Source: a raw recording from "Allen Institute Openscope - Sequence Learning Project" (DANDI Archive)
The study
Head-fixed mice on a running wheel passively watch three 2 s greyscale natural movie clips (A, B, C) while two-photon microscopy images four visual cortical areas at two depths each. Random-order sessions come before and after training sessions with the fixed order A-B-C. The study asks whether cortical neurons come to predict a learned sequence, and whether this is common to several areas.

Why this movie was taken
It is one excerpt of many recordings, not chosen for what it shows, and may be uneventful. It is from a training session (repeats 279-289 of 500; 2 earlier training sessions), 28 min in. Awake male mouse 690567, 145 days old, Cux2-CreERT2;Camk2a-tTA;Ai93: GCaMP6f in upper-layer excitatory neurons, brighter when a cell fires. Posteromedial visual cortex (PM), 167 µm deep. Left: fluorescence, fixed contrast. Right: same field as dF/F against each pixel's median in this clip, 0% (black) to +26% (white), smoothed more; flickering speckle is noise. 142 frames over 59.32 s, about 0.42 s apart, each averaging 4 raw frames, so fast events are blurred. Pixels 1.21 µm. Motion-corrected by the authors; bleaching not corrected. Clips run back to back; A starts at 0.8 s, then every 6 s, with B and C 2 s and 4 s after each A. Recorded running speed is 0 throughout.

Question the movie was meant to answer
Does fluorescence change anywhere in this field during the repeated sequence, and if so, where, when, and with any relation to the clips?

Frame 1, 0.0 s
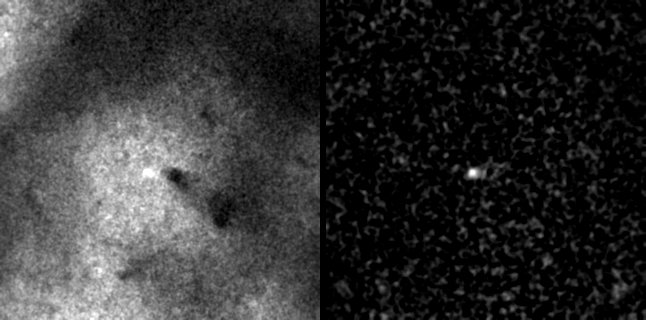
Layer 2/3 excitatory neurons of PM, a higher visual area, carry GCaMP6f here. When such a cell spikes, calcium enters through voltage-gated channels, binds the sensor and brightens it, then is pumped out over hundreds of milliseconds, so each signal outlasts its spikes. These cells receive visual drive, largely relayed from V1, along with local recurrent and feedback input. That wiring could let repeated A-B-C exposure turn a response to one clip into anticipation of the next, which is what the training sessions probe.

Most of the labelled tissue is quiet now. Diffuse fluorescence, probably from densely packed dendrites and axons plus out-of-focus cells, fills the field with few distinct somata. The dark gaps near the centre are probably blood vessels, which lack the sensor, and the broad dim band is probably the shadow of a vessel nearer the surface.

One compact, roughly soma-sized source beside the central dark gap is already active, well above its own median in dF/F, while its surroundings show only noise. It is probably a neuron that has just fired, though a bright dendrite is possible. Clip C has been on for about 1.2 s, but a single event whose onset precedes the movie cannot show that C drove it.

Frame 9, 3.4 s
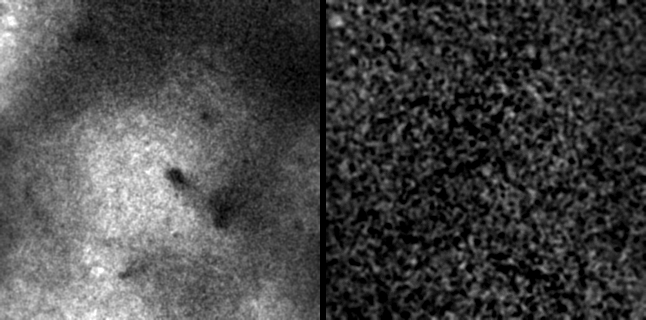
A scattered handful of PM neurons fires in turn, rather than the population responding together. The cell beside the central vessel has returned to near baseline by 0.4 s, which fits a brief burst followed by calcium clearance. The strongest event comes at 0.8 s, as C gives way to A: a neuron above the central vessel and one of two adjacent lower-field somata rise more than 30% above baseline, and the other lower soma brightens with them. The upper cell is already faintly raised at 0.4 s, so A cannot have started it. Other cells follow during A, including one next to the larger vessel gap that is bright at 1.7 and 2.1 s and gone by 2.9 s, and one higher in the field at 2.5 s. Such sparse firing is typical of layer 2/3, where inhibition keeps most cells below threshold. One pass cannot separate clip-driven from spontaneous spikes.

At 3.4 s, 0.6 s into B, few individual cells stand out, but dF/F is weakly raised across nearly the whole field. Signal rises in vessel lumens and shadowed tissue too, so much of this is probably stray light from the screen; neuropil activity may add to it in the brightest tissue.

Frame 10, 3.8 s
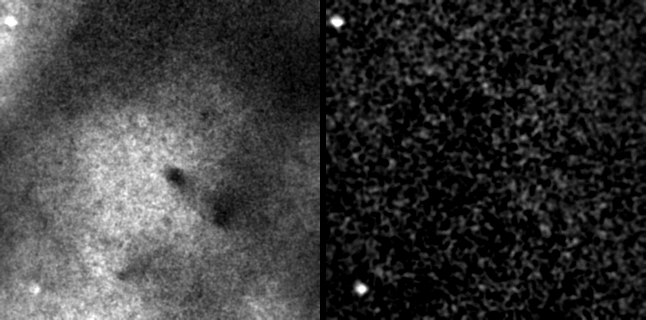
Two widely separated PM neurons become strongly active about 1 s into clip B. One lies at the edge of the bright tissue beyond the shadow band, the other in the opposite, lower part of the field. Both are compact, soma-sized and visible in raw fluorescence as well as at or near the top of the dF/F scale, so each has probably fired a burst, admitting calcium faster than it is cleared. The first was already faintly raised at 3.4 s, while the second shows no clear rise until now, so they probably did not start together. Shared drive from B could recruit distant cells with similar preferences, but coincidental spontaneous firing is equally possible until later B clips are seen.

The weak field-wide rise has largely subsided within one frame while these two cells brightened. Their somatic activity is therefore separate from it. It falls in vessel lumens as well as in tissue, which favours fading stray light, though GCaMP6f decay in the neuropil could contribute.

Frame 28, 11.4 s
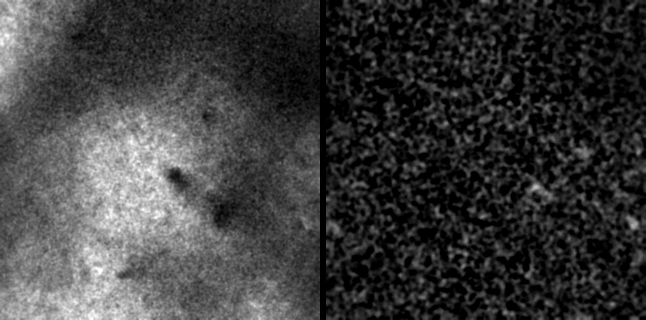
PM begins to repeat itself, with several neurons firing again at the clip phase where they fired before. The source beside the central vessel, bright at 0.0 s, fires strongly again at 5.9 s, 1.1 s into the next C. The lower soma active at 0.8 s bursts again at 6.7 s, as C gives way to A. It is still raised at 7.2 s, when other lower somata join. One of these, about two soma widths from the lower 3.8 s cell, stays bright to 7.6 s.

That lower 3.8 s cell fires again at 9.7 s, 0.9 s into the second B, almost as strongly as before, while its distant partner rises only weakly. Two matching passes each make clip drive plausible without excluding chance. Other cells keep no such phase: one above the central vessels is raised at 5.0 and 8.8 s, and one beside the larger vessel at 8.8 and 11.4 s, which fits spontaneous firing.

Field-wide dF/F falls late in C (6.3 s) and late in A (8.4 s) and rises again early in B (9.3-9.7 s), as it did at 3.4 s, so it may follow the clips.

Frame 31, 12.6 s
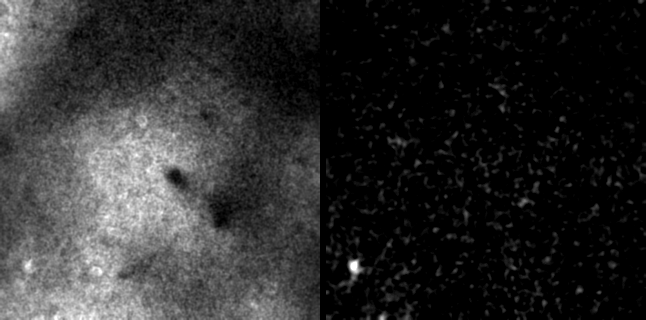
PM's vessel-side source fires in the third C in a row: it rises at 11.8 s, 1.0 s into C, in the same place as at 0.0 and 5.9 s, and is gone by 12.2 s. C drive is now its likeliest cause. A source at the lower edge of the field peaks at 12.2 s, 1.4 s into C, where it was weakly raised late in C at 0.4 and 6.3 s.

It fades as the lower soma that fired at the two earlier C-to-A switches bursts again at 12.6 s, rising within one frame. Stray light is still at its late-C level, so these spikes began before A reached the screen. Drive from the end of C and anticipation of A both fit, and a fixed order cannot separate them.

Field-wide dF/F falls late in C, as at 6.3 s, by a similar absolute amount in vessel lumens, shadowed tissue and bright tissue. That favours dimmer light from the screen over quieter neuropil or a depth shift. Ring-shaped somata, with GCaMP6f in the cytoplasm around a dark nucleus, may stand out simply because this haze has thinned.

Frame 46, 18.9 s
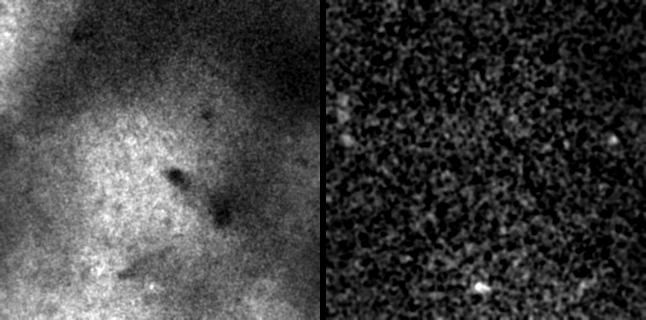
PM's active neurons keep rough clip phases but skip passes. The lower soma of the C-to-A switch peaks at 13.0 s and is at baseline by 14.7 s, as calcium clears. At 13.9 s, 1.1 s into A, a source in the bright tissue fires where one was active at the same phase at 1.7-2.1 s. Late in A, a neuron beside the shadow band and a lower cell brighten at 14.3 s; the first peaks at 14.7 s as another joins beyond the band. All are gone by 16.0 s. This fits late-A drive, anticipation of B or chance co-firing.

The lower B-active cell gives only a weak rise at 16.0 s, 1.2 s into B, and the vessel-side source is silent through the next C, so neither responds every time. At 18.9 s, 0.1 s into A, another lower neuron is bright; it was weakly raised at A onset at 13.0 s too. The usual switch soma stays silent.

Field-wide dF/F is low at 13.5 s, 0.7 s into A, and high at 18.9 s, 0.1 s into A. These are different moments of the clip, so it can still follow the screen, with some neuropil activity in the brightest tissue.

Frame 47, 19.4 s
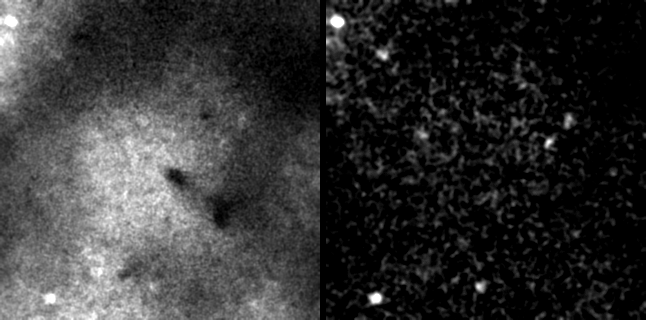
Several PM neurons become active together early in clip A. Two somata, one in the bright tissue beyond the shadow band and one in the far lower part of the field, go from no clear signal to the top of the dF/F scale in one frame. Both stand out in raw fluorescence, so each probably fired a burst. At 0.6 s into A, the timing allows for visual latency and sensor rise. The lower one is the cell that fired at 7.2-7.6 s, at the same phase of A, and a weaker source near the shadow band was also active then. Both were quiet at this phase at 13.5 s, so A drive gains support but is not reliable. The upper cell also fired at 3.8 s, during B, so it is not confined to A.

The lower soma bright at 18.9 s is dimming as calcium clears. Field-wide dF/F drops by a similar absolute amount in vessel lumens, shadowed and bright tissue, which fits light from the screen changing as A proceeds better than neuropil falling silent.

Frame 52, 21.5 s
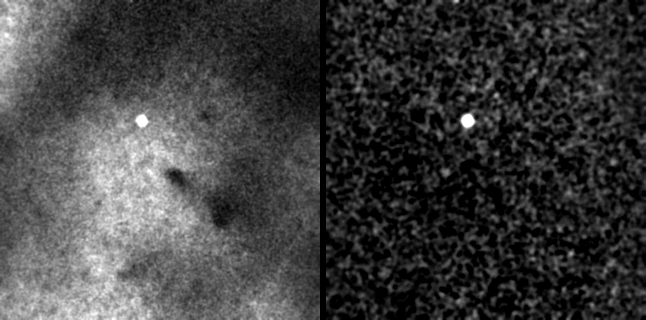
One PM neuron fires a burst around the A-to-B switch strong enough to reveal its dendrites. Its soma, above the central vessel, shows no signal at 20.6 s but saturates at 21.0 s, 0.2 s into B, with thin processes radiating from it, one running toward the vessel. Calcium probably entered these dendrites as spikes back-propagated. By 21.5 s the processes have faded while the soma stays saturated, as expected if thin dendrites clear calcium faster through their larger surface-to-volume ratio, though the brighter background may help hide them. The same soma fired at 0.8 s, at the C-to-A switch, so it is not tied to one clip phase.

The neuron beside the shadow band peaks first, at 20.6 s, 1.8 s into A, matching its burst at 14.7 s. Late-A drive or anticipation of B now fits better than chance. Two other sources accompany the large burst; all are near baseline by 21.5 s. The 19.4 s cells have cleared by 20.2 s. Field-wide dF/F bottoms at 20.2 s, late in A, and recovers early in B, in vessel lumens as much as in tissue, as stray light from the screen would.

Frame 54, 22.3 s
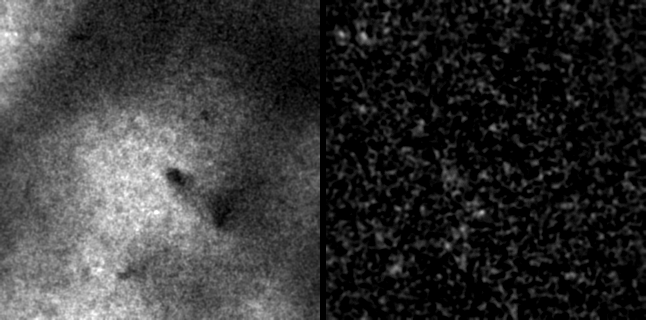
The PM neuron whose dendrites showed stops firing: its soma is still saturated at 21.5 s, leaves only a faint trace at 21.9 s (1.1 s into B), and is undetectable by 22.3 s. Spiking has probably ended and calcium is being pumped out. The fall to about a quarter in one frame is no steeper than after several other bursts here, so tissue movement is not needed to explain it.

The lower-field neuron that fires in B appears again at 21.9 s, 1.1 s into the clip, and is gone by 22.3 s. It has now fired at this phase in four B clips running, at 3.8, 9.7, weakly at 16.0, and 21.9 s, so B drive is likely. At 22.3 s, two neighbouring sources beyond the shadow band are moderately raised, with weaker patches below the central vessels.

Field-wide dF/F falls late in B by a similar absolute amount in vessel lumens, shadowed and bright tissue, which fits light from the screen following the clip rather than neuropil falling silent.

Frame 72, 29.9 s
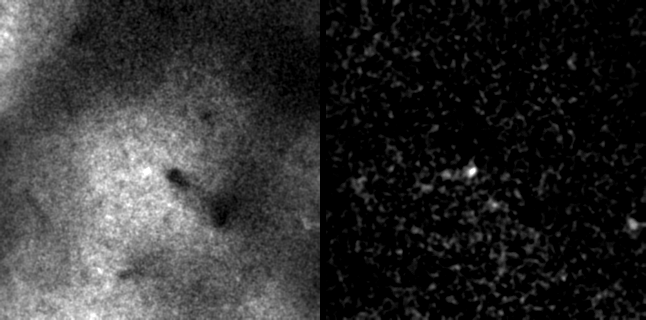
PM's neurons again take turns at familiar clip phases. The two adjacent lower-field somata that brightened together at 0.8 s are silent at 23.6 s, strongly bright at 24.8 s, as A begins, and gone by 26.1 s. The stronger is the C-to-A switch cell, now active at four of five switches. At 25.2 s, 0.4 s into A, the lower cell seen early in A at 7.6 and 19.4 s joins. A source near the central vessel fires at 26.9 s, just into B, as it did at 21.0 s.

The neuron above the central vessel shows as a faint ring at 24.8 and 27.3 s. Its saturation at 28.6 s, 0.2 s before C, is a burst, cleared by 29.0 s. With bursts also at 0.8 and 21.0 s, it keeps no clip phase.

At 29.9 s, 1.1 s into C, the vessel-side source fires again after skipping the C before. A cell at the field's edge is bright in both C clips (23.6-24.0 and 29.4-29.9 s), though weakly raised in B at 27.3 s, and another source in the bright tissue saturates at 29.4 s. C tuning is likely for the vessel-side source and hinted for the edge cell.

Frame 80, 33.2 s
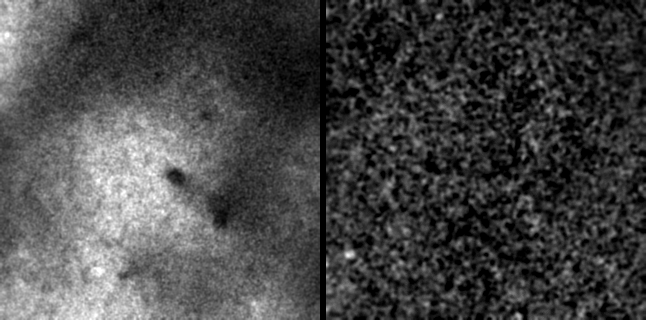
PM replays its C-to-A and early-A order with the same cells. The C-active sources beside the central vessel and at the field's edge are gone by 30.3 s. The lower switch soma then bursts at 30.7 s, just before A, while stray light is still at its late-C level, so its spikes began before A appeared. It fades at 31.1 s as two early-A cells brighten, one beyond the shadow band and one in the lower field; all have cleared by 32.0 s. The lower early-A cell also fired at 7.6, 19.4 and 25.2 s, and the upper one at 19.4 s, so A drive is well supported for the lower cell.

The neuron beside the shadow band fires at 32.4 s, 1.6 s into A, as it did late in A at 14.7 and 20.6 s, and is fading at 32.8 s when a source beside the larger vessel rises.

At 33.2 s dF/F rises across the field, as early in each earlier B. It rises in vessel lumens and shadowed tissue too, which favours light from the screen, with a larger rise in bright tissue that may be neuropil. A compact source near the switch soma still stands out, probably a neighbour firing.

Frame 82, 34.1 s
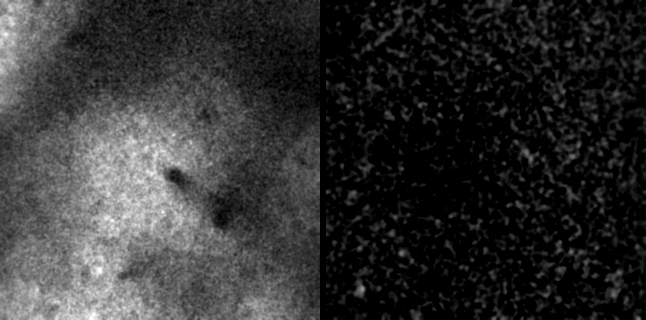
PM's B-active lower neuron fires again in clip B. The compact source active at 33.2 s is back in the noise by 33.7 s, consistent with a small, brief burst. By then the soma closer to the field's lower edge has brightened sharply, 0.9 s into B. It appears as a ring in raw fluorescence, with GCaMP6f in the cytoplasm around a darker nucleus, and has probably fired a burst. By 34.1 s it is much fainter, as calcium clears.

It sits where a soma fired about 1 s into B at 3.8, 9.7, 16.0 and 21.9 s, and skipped only the B at 26.8 s, so B drive is now its likeliest cause. No comparable group joins it, which shows how few cells carry this moment of the clip here.

Field-wide dF/F falls steeply by 34.1 s, several times more in the bright tissue around the central vessels than in their lumens or the shadowed tissue. A change in screen light alone would be more uniform, so neuropil falling silent or a slight depth shift probably adds to it.

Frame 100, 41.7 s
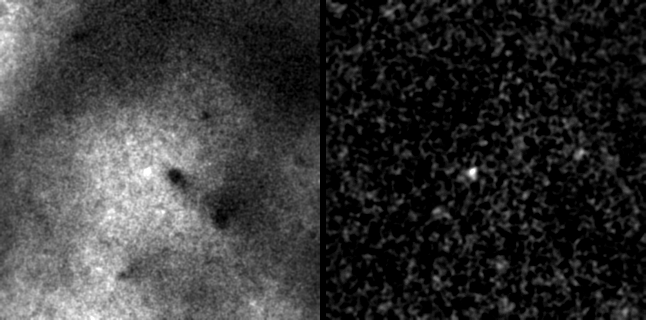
PM's vessel-side source fires in both C clips here, strongly at 35.8 s, 1.0 s into C, and again at 41.7 s, 0.9 s into C. Each event is over within one or two frames. With 29.9 s, that makes three C clips in a row, so C drive is well supported. The cell at the field's edge, active in the two preceding C clips, is bright at 35.3 s but silent at 41.7 s.

At 37.0 s, 0.2 s into A, the switch soma is silent and the lower neuron seen at 18.9 s fires instead, as it did then. The cell beyond the shadow band follows at 37.4 s, early in A as at 19.4 and 31.1 s.

The largest group of the movie so far appears late in A. At least eight scattered somata are bright at 38.3-38.7 s, including the neuron beside the shadow band at its usual phase, and most have cleared by 39.5 s. It begins before B, so B cannot have started it. Shared late-A drive, anticipation of B or a brief rise in excitability all fit, since several members had not fired at this phase before.

Field-wide dF/F is low late in C (36.6 s) and into A, as in earlier passes.

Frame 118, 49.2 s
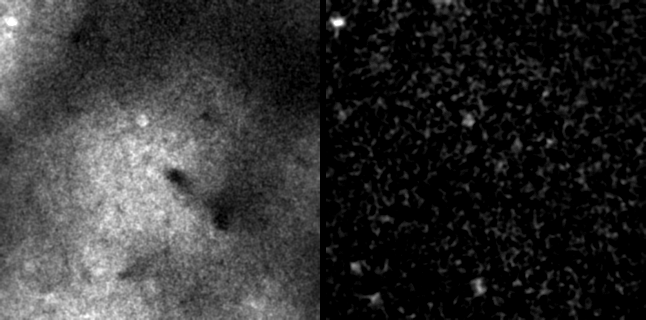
PM runs through its familiar sequence of cells almost in full. The two adjacent lower-field somata fire by 42.9 s, at A onset, in the same places as at 0.8 and 24.8 s. The early-A lower cell and the one beyond the shadow band follow at 43.3 s, the neuron beside the shadow band at 44.6 s, 1.8 s into A, and the lower B cell at 45.9 s, 1.1 s into B. The vessel-side source then fires at 48.0 s, 1.2 s into C, its fourth C in a row. Different cells thus mark different moments of the clips, as expected if each is driven by particular visual content.

Both paired somata are silent by 44.2 s, but the weaker one fires again at 45.0 s, 0.2 s into B, so it is not confined to the C-to-A switch. The stronger, the switch cell, fires again at 48.8 s. The neuron above the central vessel saturates at 48.4-48.8 s, late in C, again at a phase of its own. At 49.2 s, 0.4 s into A, the cell beyond the shadow band is bright once more.

Field-wide dF/F rises early in B (45.4 s) and bottoms late in B (46.7 s), as in earlier passes.

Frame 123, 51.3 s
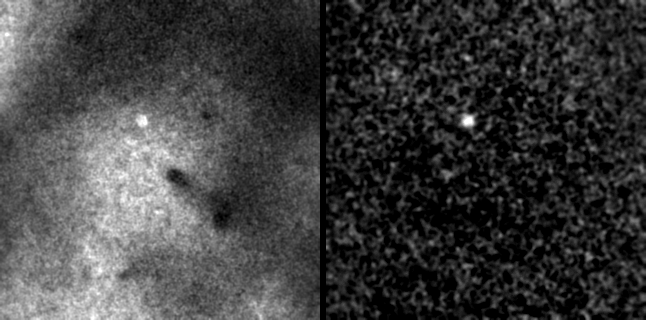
PM passes activity through single neurons during A, then to a small group around the A-to-B switch. One soma on the far side of the small vessel gap is silent at 49.2 s, saturates at 49.6 s, 0.8 s into A, and fades sharply by 50.1 s, consistent with a brief burst. It also fired 0.9 s into A at 25.7 s, and a weaker source near the shadow band that joins it was active at this phase at 7.6 and 25.7 s. The early-A cells have largely cleared by then.

At 50.5 s, 1.7 s into A, two distant somata brighten strongly, one in the lower field and the neuron beside the shadow band. The latter has now fired late in A at 14.7, 20.6, 32.4, 38.7, 44.6 and 50.5 s, always starting before B, so late-A drive is its simplest explanation. The lower cell is gone by 50.9 s while the other is still dimming.

The neuron above the central vessel, fading at 49.2 s from its 48.8 s burst, fires again at 50.9 s, 0.1 s into B, and remains bright at 51.3 s. A neighbour that often fires just into B rises with it at 50.9 s. A field-wide rise follows at 51.3 s, larger in vessel lumens and shadowed tissue than in bright tissue, which fits light from the screen.

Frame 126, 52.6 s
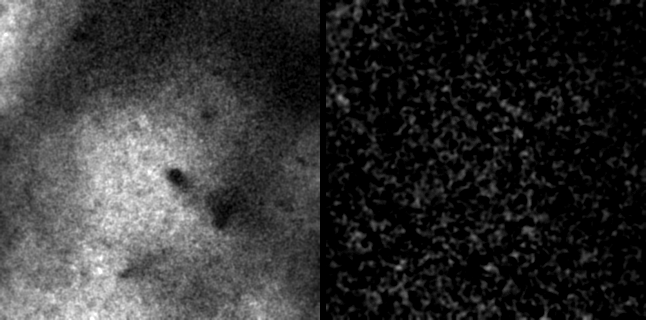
PM becomes almost silent through the rest of clip B. The neuron above the central vessel stops firing and clears its calcium: still near the top of the dF/F scale at 51.3 s, it leaves only a faint spot in raw fluorescence at 51.7 s and is gone by 52.2 s. Its burst therefore does not continue through B. One lower-field source is weakly raised at 52.2 s, 1.4 s into B, and back near noise by 52.6 s, at most a small burst. The lower B cell does not fire here, as it also did not in the B clips at 26.8 and 38.8 s, so its B response is frequent but not obligatory. None stands out just before C.

Field-wide dF/F falls, rises and falls again in successive frames. The first loss and the rise are concentrated in the bright tissue and barely touch the shadowed tissue, unlike the uniform change that screen light gives. Neuropil activity or slight depth shifts could cause them.

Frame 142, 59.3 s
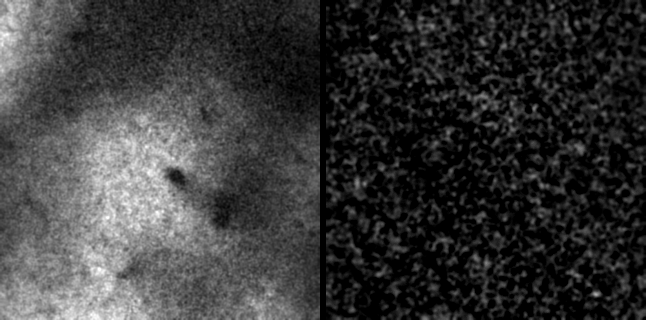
PM's vessel-side source responds to C once more. It is silent at 52.6 s but near the top of the dF/F scale at 53.9 s, 1.1 s into C, is visible in raw fluorescence, and is gone by 54.7 s. It has now fired about 1 s into eight of the ten C clips seen at that phase, including the last five, so C drive is by far the likeliest reading. At 59.3 s it is quiet, but C is only 0.5 s old, so the movie ends before testing it again.

A lower-field soma not seen at earlier switches fires by 54.7 s, just before A, while the usual switch cell is silent. As at 18.9 and 37.0 s, when the switch cell was also silent, the other lower neuron fires at 55.1 s, 0.3 s into A. The cell beyond the shadow band is bright at 55.1-55.5 s, early in A, as in earlier passes.

The field-wide rise by 57.2 s, early in B and about equal in vessel lumens, shadowed and bright tissue, again fits light from the screen. Overall, activity stays sparse but repeats with the clips, cell by cell; whether any of it is learned prediction remains unproven.

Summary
PM's layer 2/3 excitatory neurons combine visual, local and feedback input. Spikes admit calcium, which brightens GCaMP6f until the calcium is cleared. Few somata are active at once, probably because inhibition keeps most cells below threshold, but the same cells return at the same clip phase. A source beside the central vessel fires 0.9-1.2 s into eight of ten C clips. A lower soma fires at seven of ten C-to-A switches. Another fires 0.4-0.8 s into A, one beside the shadow band late in A (14.7, 20.6, 32.4, 38.7, 44.6, 50.5 s), and one about 1 s into B. The neuron above the central vessel, whose dendrites show at 21.0 s, keeps no single phase. The largest group, at 38.3-38.7 s, starts late in A. Field-wide dF/F also follows the clips, peaking early in most B clips and lowest late in A or C. This clip-locked part is at least as large in shadowed tissue and vessel lumens as in bright tissue, so it is probably stray light from the screen. Other fluctuations are larger in bright tissue and could be neuropil or slight depth shifts.

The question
Yes. Fluorescence changes in brief somatic events, and most recurring cells are tied to the clips: ten of eleven sources with at least three bursts repeat by phase more than expected when each pass is shifted at random. Many keep their phases in this field in the previous day's session. In this mouse's earlier random-order session, 8 µm deeper, sources at matching places fire in C after grey or B, and late in A when C or grey follows, so clip content explains those without a learned order. Learned prediction is not shown: a fixed order cannot separate the end of one clip from anticipation of the next.

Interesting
1. Clip-locked cells keep their timing but skip passes. In V1, natural-movie responses are likewise brief episodes with timing steadier than gain (PMC8397750). Gaze, arousal or focus could gate them here. I am confident of the timing, unsure of the gate. Align all 500 repeats with pupil and eye position.

2. The lower switch soma starts before A reaches the screen, at 12.6 and 30.7 s. Late-C drive or anticipation of A could explain it. In V1, activity resembling anticipation of the next sequence was already present before training (PMC10849505). At the three switches it skips, another lower soma fires strongly; this may be chance. Compare C followed by A with C followed by other clips after training.

3. At 21.0 s a saturated soma shows radiating processes, which fade by 21.5 s while it stays bright. Back-propagating spikes with faster dendritic clearance could explain this; so could a slight focus change or brighter background. I am confident of the processes, unsure of the mechanism. Fast volumetric imaging with a structural marker would separate these.

